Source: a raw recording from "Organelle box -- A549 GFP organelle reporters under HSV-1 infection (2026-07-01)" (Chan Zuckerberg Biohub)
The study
Live human A549 lung adenocarcinoma cells, each well carrying one GFP-tagged organelle marker, were left uninfected or infected with mCherry-tagged herpes simplex virus 1 (HSV-1) at MOI 3 and imaged by spinning-disk confocal every 3 h.

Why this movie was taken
It is one of 9 uninfected control fields (well A6) for the CLTA marker, for comparison with 16 infected fields (well B6). The collection records organelles with and without infection; this field was not chosen for any event. Four panels show one field: top left, GFP-CLTA (marker for clathrin-coated vesicles), maximum projection that may not span the full cell depth; top right, label-free phase reconstructed from brightfield, one plane; bottom left, the viral mCherry channel, one plane (no virus was added here); bottom right, Hoechst (DNA), one plane. Scale 0.351 µm per pixel. Only 7 frames, at 0, 3, 6, 9, 12, 15 and 18 h after virus was added to the infected wells; cells can move, divide or detach unseen between frames. Fluorescence is shown with gamma 0.7 and fixed contrast; the brightest parts can saturate. Bleaching, drift and focus are uncorrected. Fields of one well may overlap and are not independent replicates.

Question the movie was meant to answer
Without virus, what do the GFP-CLTA signal, cell shape, cell coverage and nuclei look like over 18 h, and does anything change?

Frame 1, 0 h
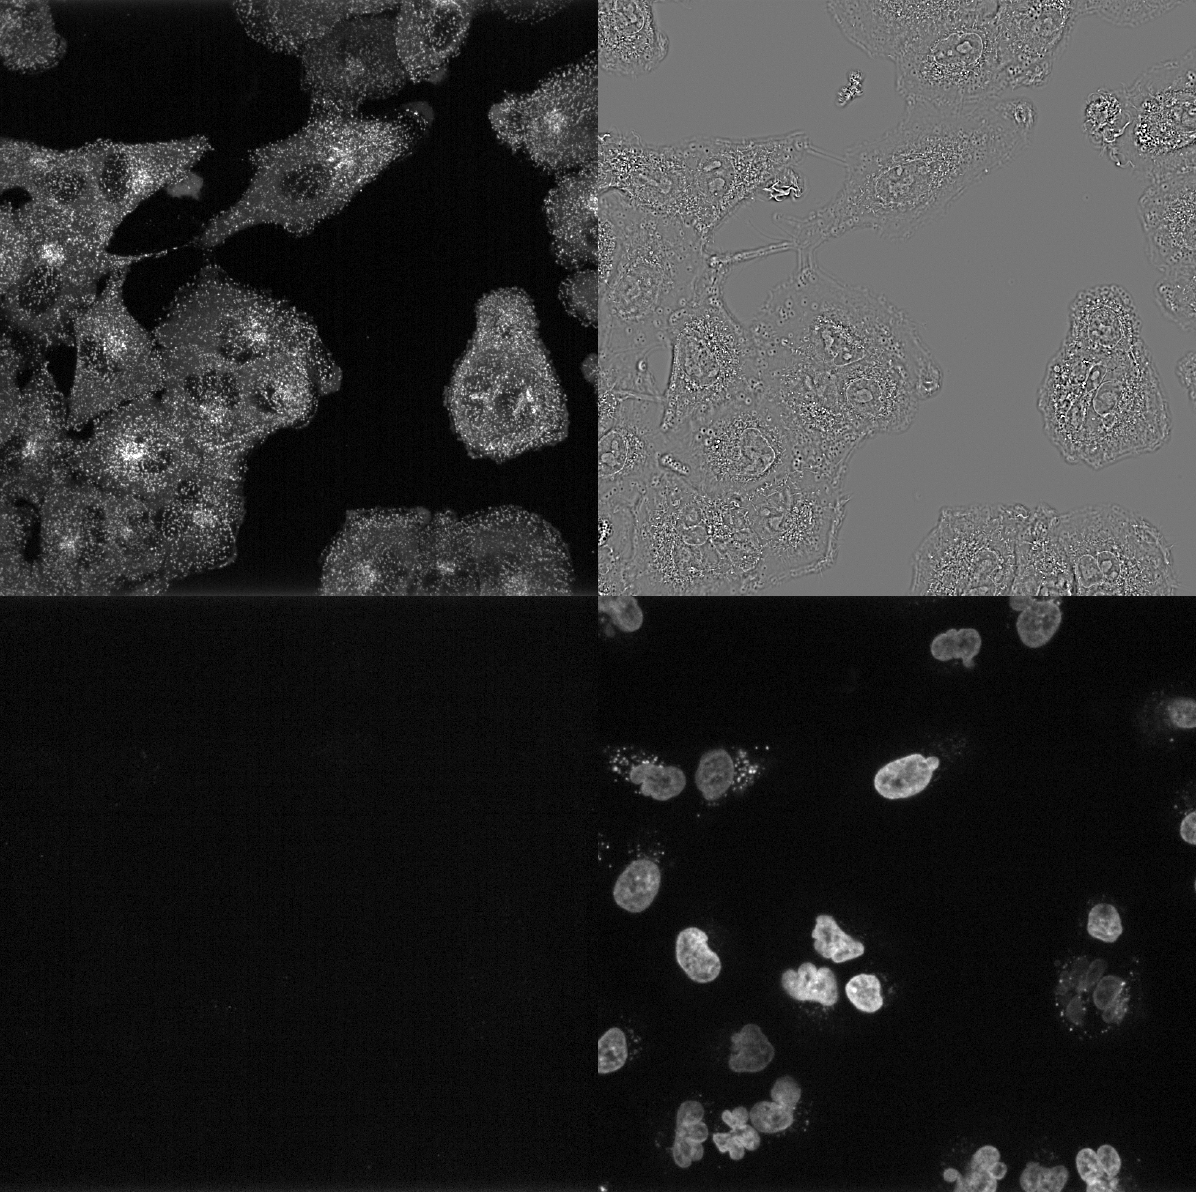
These A549 lung epithelial cells are running ordinary membrane traffic, with no virus added. Clathrin, whose light chain A carries the GFP, assembles into coats that bud vesicles from the plasma membrane during endocytosis and from the trans-Golgi network and endosomes during sorting. Both pools seem present: fine CLTA puncta are scattered across each cell out to its margins, probably many of them coated pits and vesicles, and a denser cluster beside many nuclei probably marks the Golgi and endosome region. The diffuse signal between puncta probably includes unassembled clathrin. In other cultured cells coated pits last about a minute and flat clathrin plaques a few minutes (PMC2731173), so frames 3 h apart can report how the pools are distributed but not individual budding events.

The cells are attached and spread in islands over a little more than half the field, with open substrate between them, and thin processes link some neighbours. No nucleus shows clear mitotic condensation. Several nuclei are lobed or clustered. In the isolated group, several dim nuclei lie beside a larger one with no clear border between them; they may share one multinucleate cell, perhaps from earlier faulty divisions, or belong to two tightly packed cells. This irregularity exists without HSV-1. Hoechst-positive specks beside some nuclei may be dye held in lysosomes, though cytoplasmic DNA is possible. The viral mCherry channel is essentially dark, as expected. The coming frames test how stable this baseline is.

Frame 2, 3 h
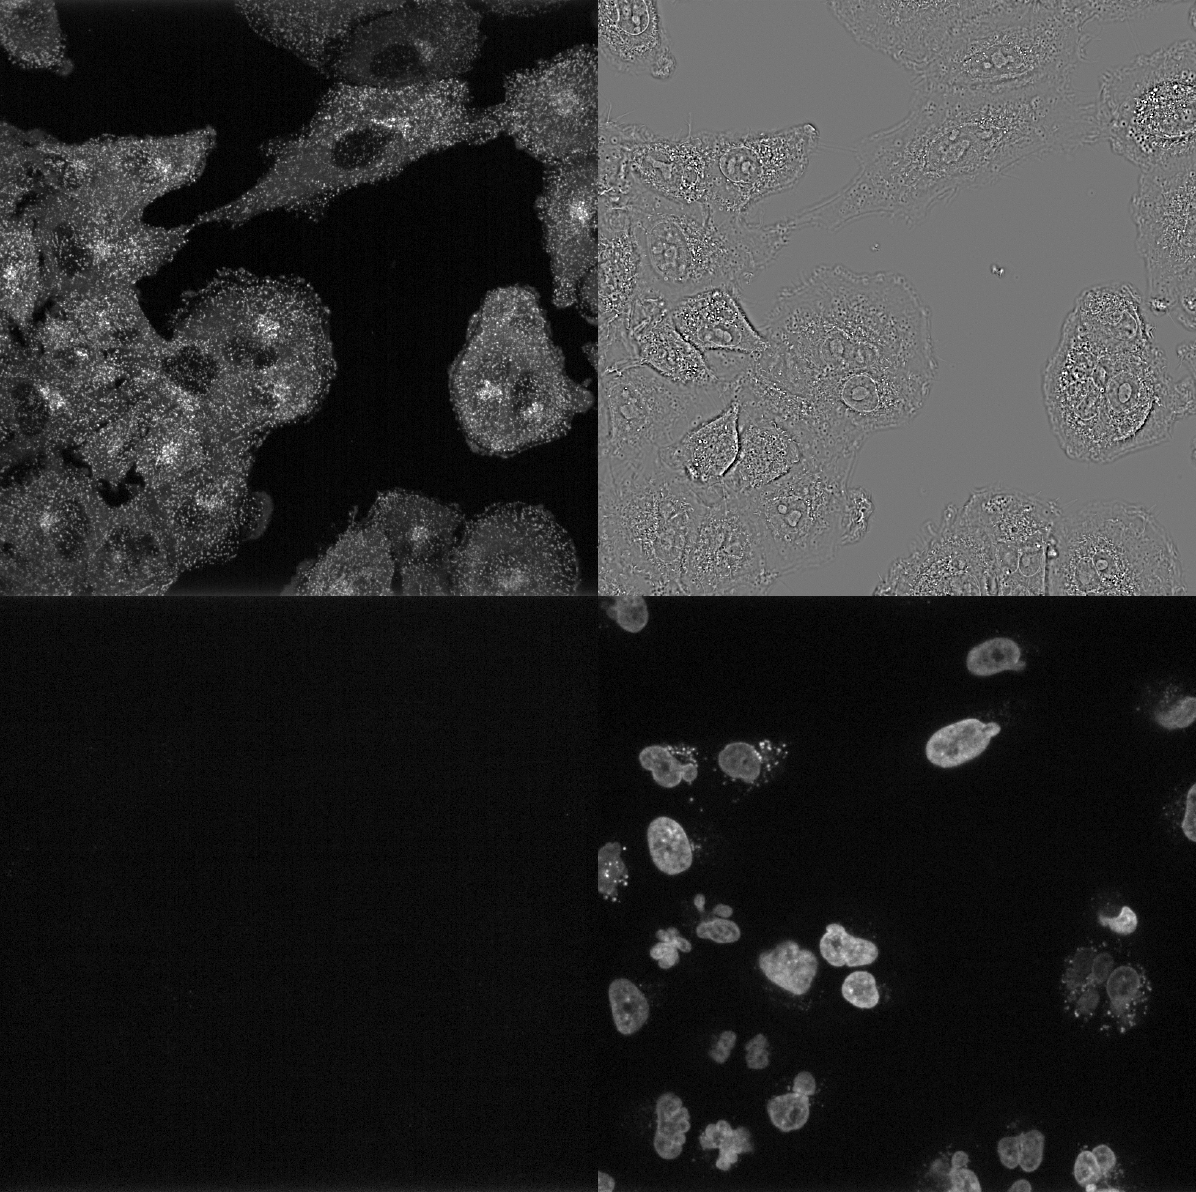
Two cells in the left island probably divided during this interval. Where single nuclei lay at 0 h, one kidney-shaped and one dim, there are now two close pairs of smaller nuclei, each within paired compact cells with sharp phase borders, as expected of daughters still respreading. Mitosis itself fell between frames. One pair is abnormal: one nucleus is deeply lobed and the other has small DNA bodies beside it, probably micronuclei from lagging or mis-segregated chromosomes. This supports the earlier suggestion that faulty divisions shape these nuclei, without virus.

Around them the cells keep migrating and spreading. The elongated cell's leading end now reaches the neighbouring cells, and the left island has closed much of its internal gap. CLTA puncta and juxtanuclear clusters persist across these changes, including near the new nuclei, so clathrin's overall distribution looks stable. In the large multinucleate cell, elongated CLTA patches are now two compact clusters, perhaps Golgi or endosomal rearrangement. The mCherry channel stays dark.

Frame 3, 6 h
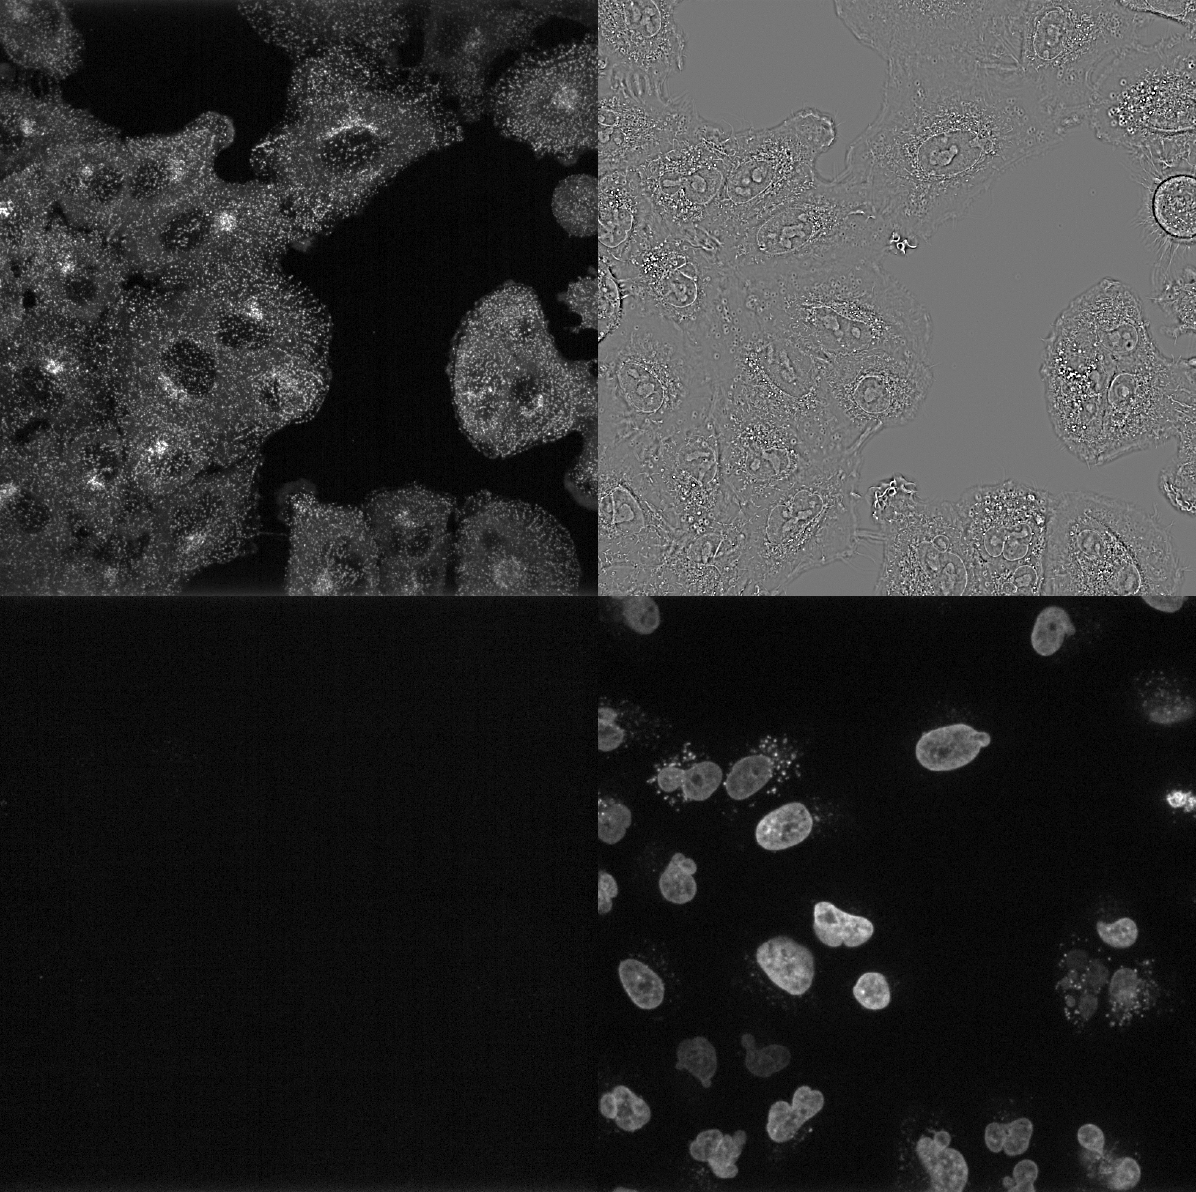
One cell at the right edge of the field has entered mitosis. It was spread at 3 h with a strong juxtanuclear CLTA cluster. It is now a smooth sphere held by fine retraction fibres, with bright, clumped chromatin, which favours mitosis over apoptosis. Its CLTA signal is fine and dispersed with no central cluster, probably because the Golgi and endosomal membranes that carry these coats scatter as cells divide.

In the left island, the compact cells have flattened. In the lower pair, the nuclei have enlarged and dimmed as chromatin decondensed, supporting the earlier division reading. From the abnormal upper pair, one nucleus has probably moved about 20 µm and still has two small DNA bodies, now pressed against it, as expected if micronuclei from a faulty division persist into interphase. A lobed nucleus cut off by the left edge may be its sister.

An island cell has crawled about 40 µm toward the elongated cell, which has lost its long process and broadened, so the two now share a wide contact. Spreading has also closed the island's internal gap. In the isolated group, the CLTA cluster by the dim nuclei is looser again, suggesting fluctuation rather than lasting compaction. Elsewhere puncta and juxtanuclear clusters persist, and mCherry stays dark.

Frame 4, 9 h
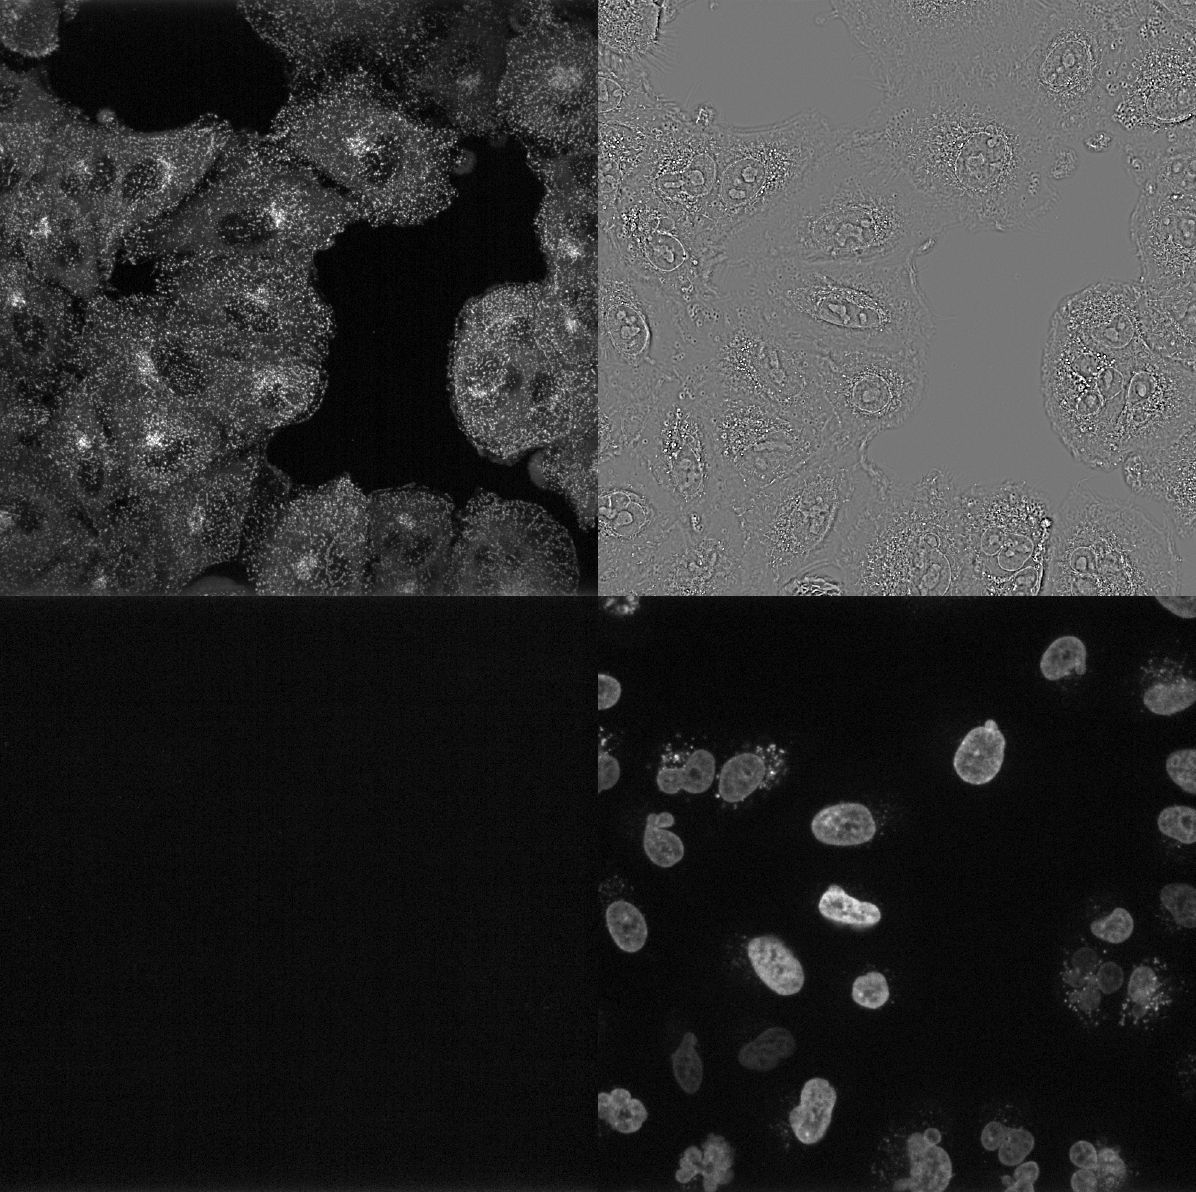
The cell that had rounded for mitosis at the right edge has probably finished dividing. Two compact nuclei now lie there, one above the other, in flat cells with CLTA puncta and a dense cluster again, consistent with Golgi and endosomal membranes reassembling after division. Cells entering from outside the field could also explain this. At the upper left corner, a previously spread cell has compacted, with clumped chromatin and finer, more even CLTA, so it may be entering mitosis, though the edge cuts it off.

In the left island, the cell that crawled toward the elongated cell has moved another 21 µm or so toward open substrate. Its CLTA cluster stays on the leading side of its nucleus, and a small gap has opened behind it. The formerly elongated cell has become more compact; its nucleus has turned about a quarter, and its elongated CLTA band has gathered into a juxtanuclear cluster, probably as its Golgi reoriented.

The left island now meets the lower cells, and the isolated group has broader contact with its neighbours. The nucleus with two small DNA bodies still carries them. mCherry stays dark, so this remodelling occurs without detectable virus.

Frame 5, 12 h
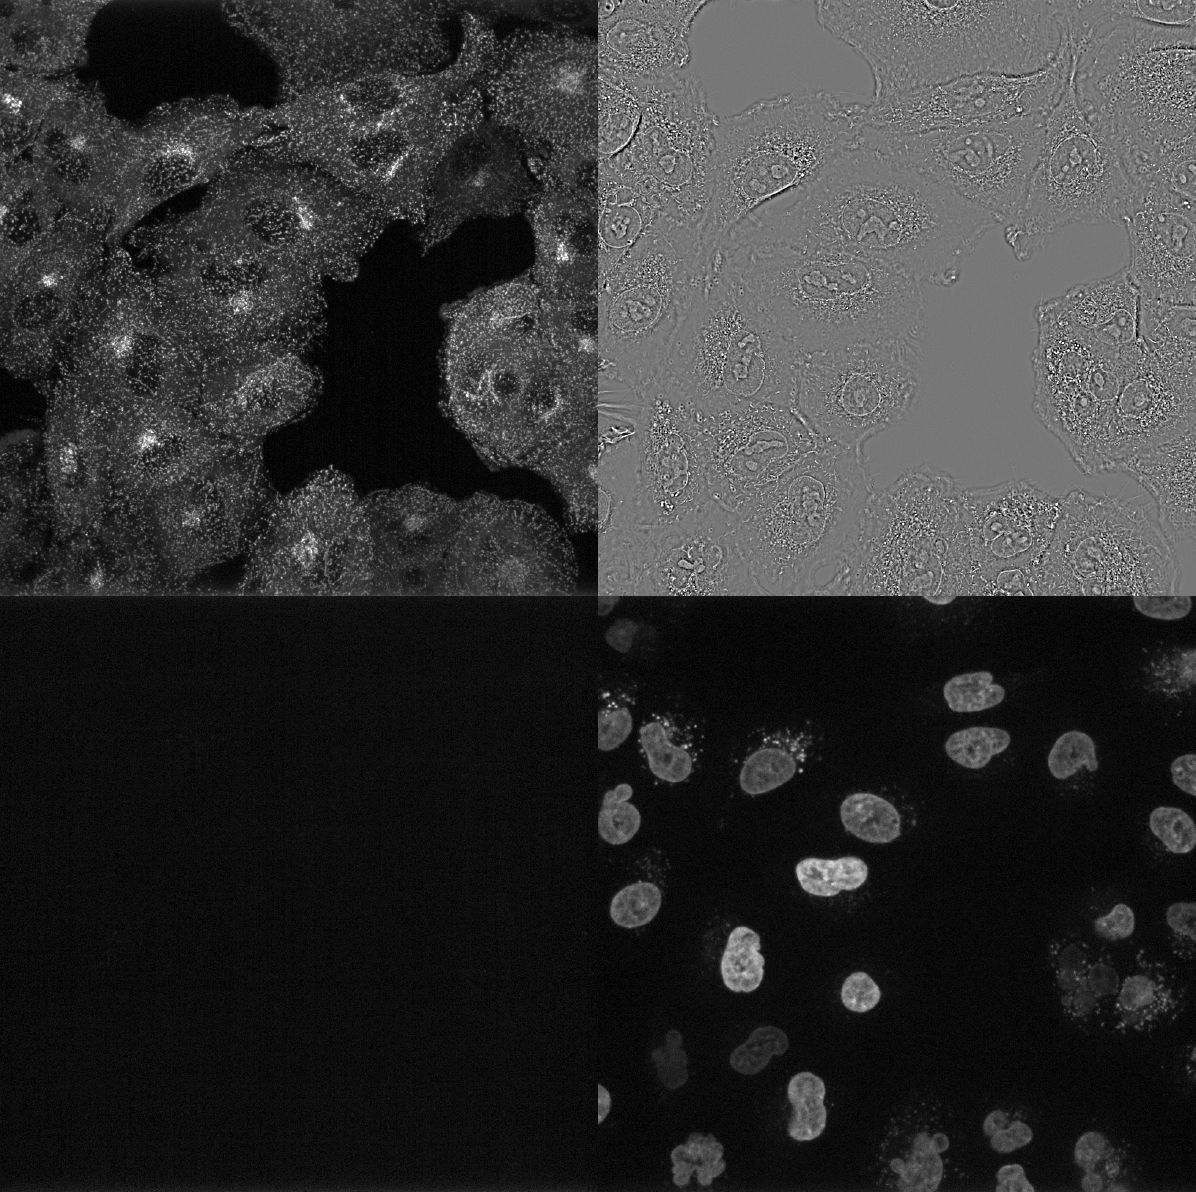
The large cell at the top of the central gap has probably divided. Its single nucleus with a small attached bleb at 9 h has given way to two notched nuclei of equal size and nearly equal Hoechst content, one above the other in flattening, adjoining cells. An elongated CLTA cluster already lies beside each, so Golgi and endosomal coats have probably regathered, as at the right edge after the previous mitosis. The bleb is no longer distinct; its DNA may have joined a daughter nucleus, but division went unseen.

The neighbouring cell with weak CLTA has crawled about 34 µm toward the open substrate, carrying its cluster along and narrowing the gap from above. In the left island, the small gap behind the crawling cell has nearly closed while a narrow cleft has opened along that cell's border with its upper neighbours, and bare substrate has appeared at the left edge. These openings are small, so coverage still rises overall.

The compact cell in the upper left corner has been replaced by flat cell area with a dim, unclumped nucleus, consistent with mitotic exit. The CLTA patches by the dim nuclei of the former isolated group are elongated again. mCherry stays dark.

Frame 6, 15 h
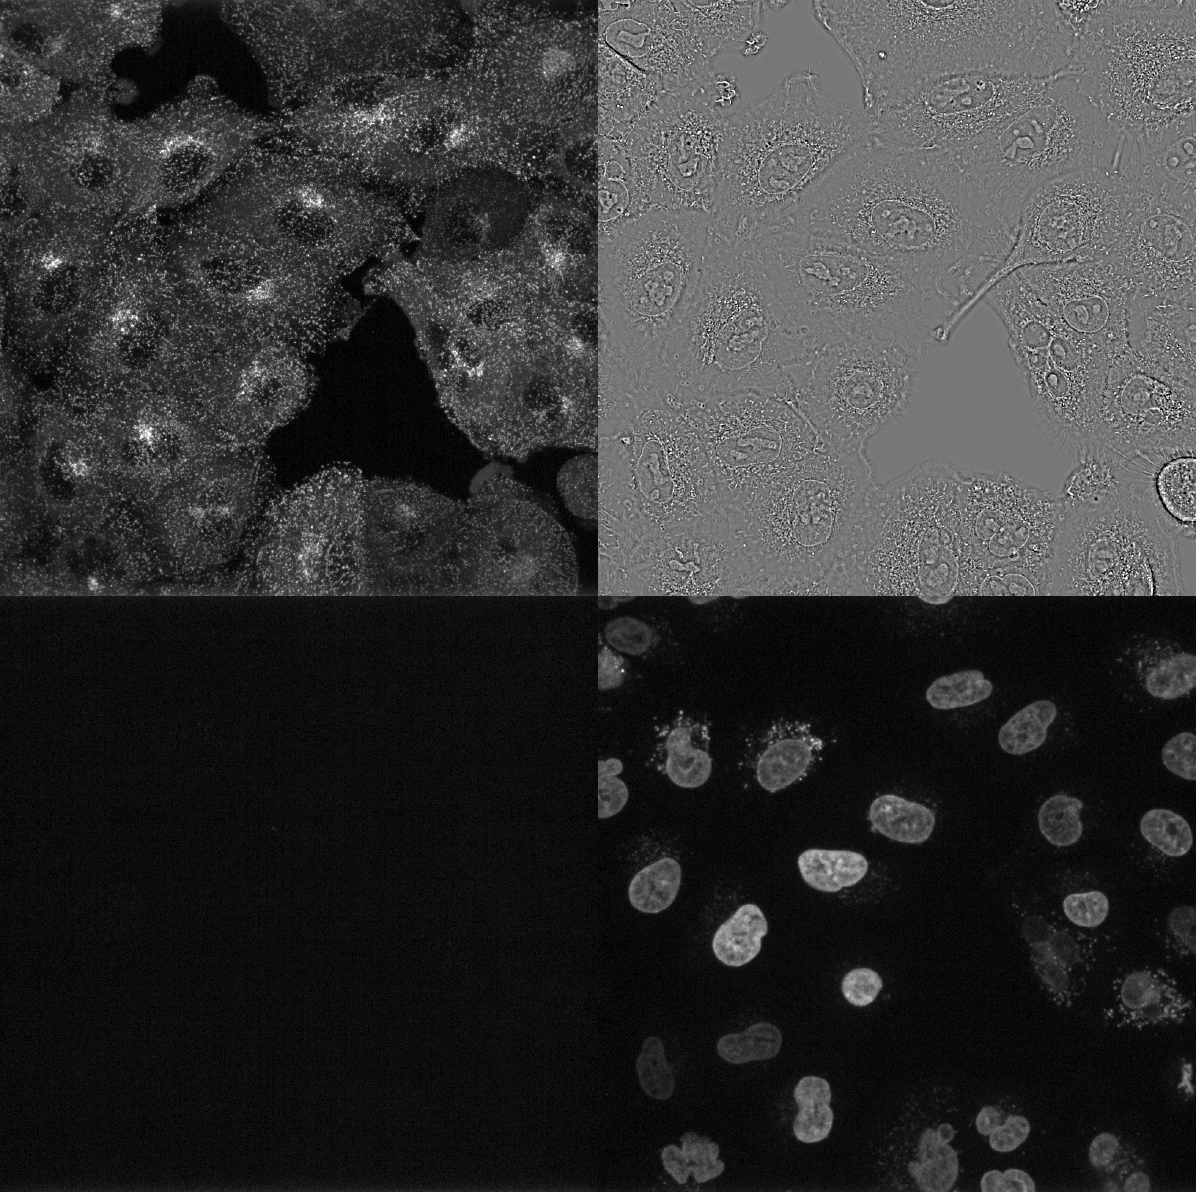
Migrating cells have nearly sealed the top of the central gap. The weakly CLTA-labelled cell's nucleus moved another 23 µm or so toward it, and a long, narrow process now crosses the gap, probably from this cell. The former isolated group has stretched toward the same place. Its dim nuclei are drawn into a line while the larger, speck-surrounded nucleus now lies about 35 µm from them, up from about 21 µm, and each set has its own CLTA cluster. What looked like one multinucleate cell is therefore probably two neighbours, one of them holding several dim nuclei. Their CLTA patches are compact again, and these reversals probably reflect organelles rearranging as the cells change shape. The left island's cleft and the bare patch at the left edge have almost closed, so those openings were temporary.

At the lower right edge, a cell has rounded up with a compact bar of chromatin, probably a metaphase plate seen side-on. Its CLTA is dim and smooth without a central cluster, as in the 6 h mitotic cell. The presumed daughters above the gap have moved apart, each keeping its cluster, which supports division.

Elsewhere puncta and clusters persist, some nuclei remain lobed, and mCherry stays dark.

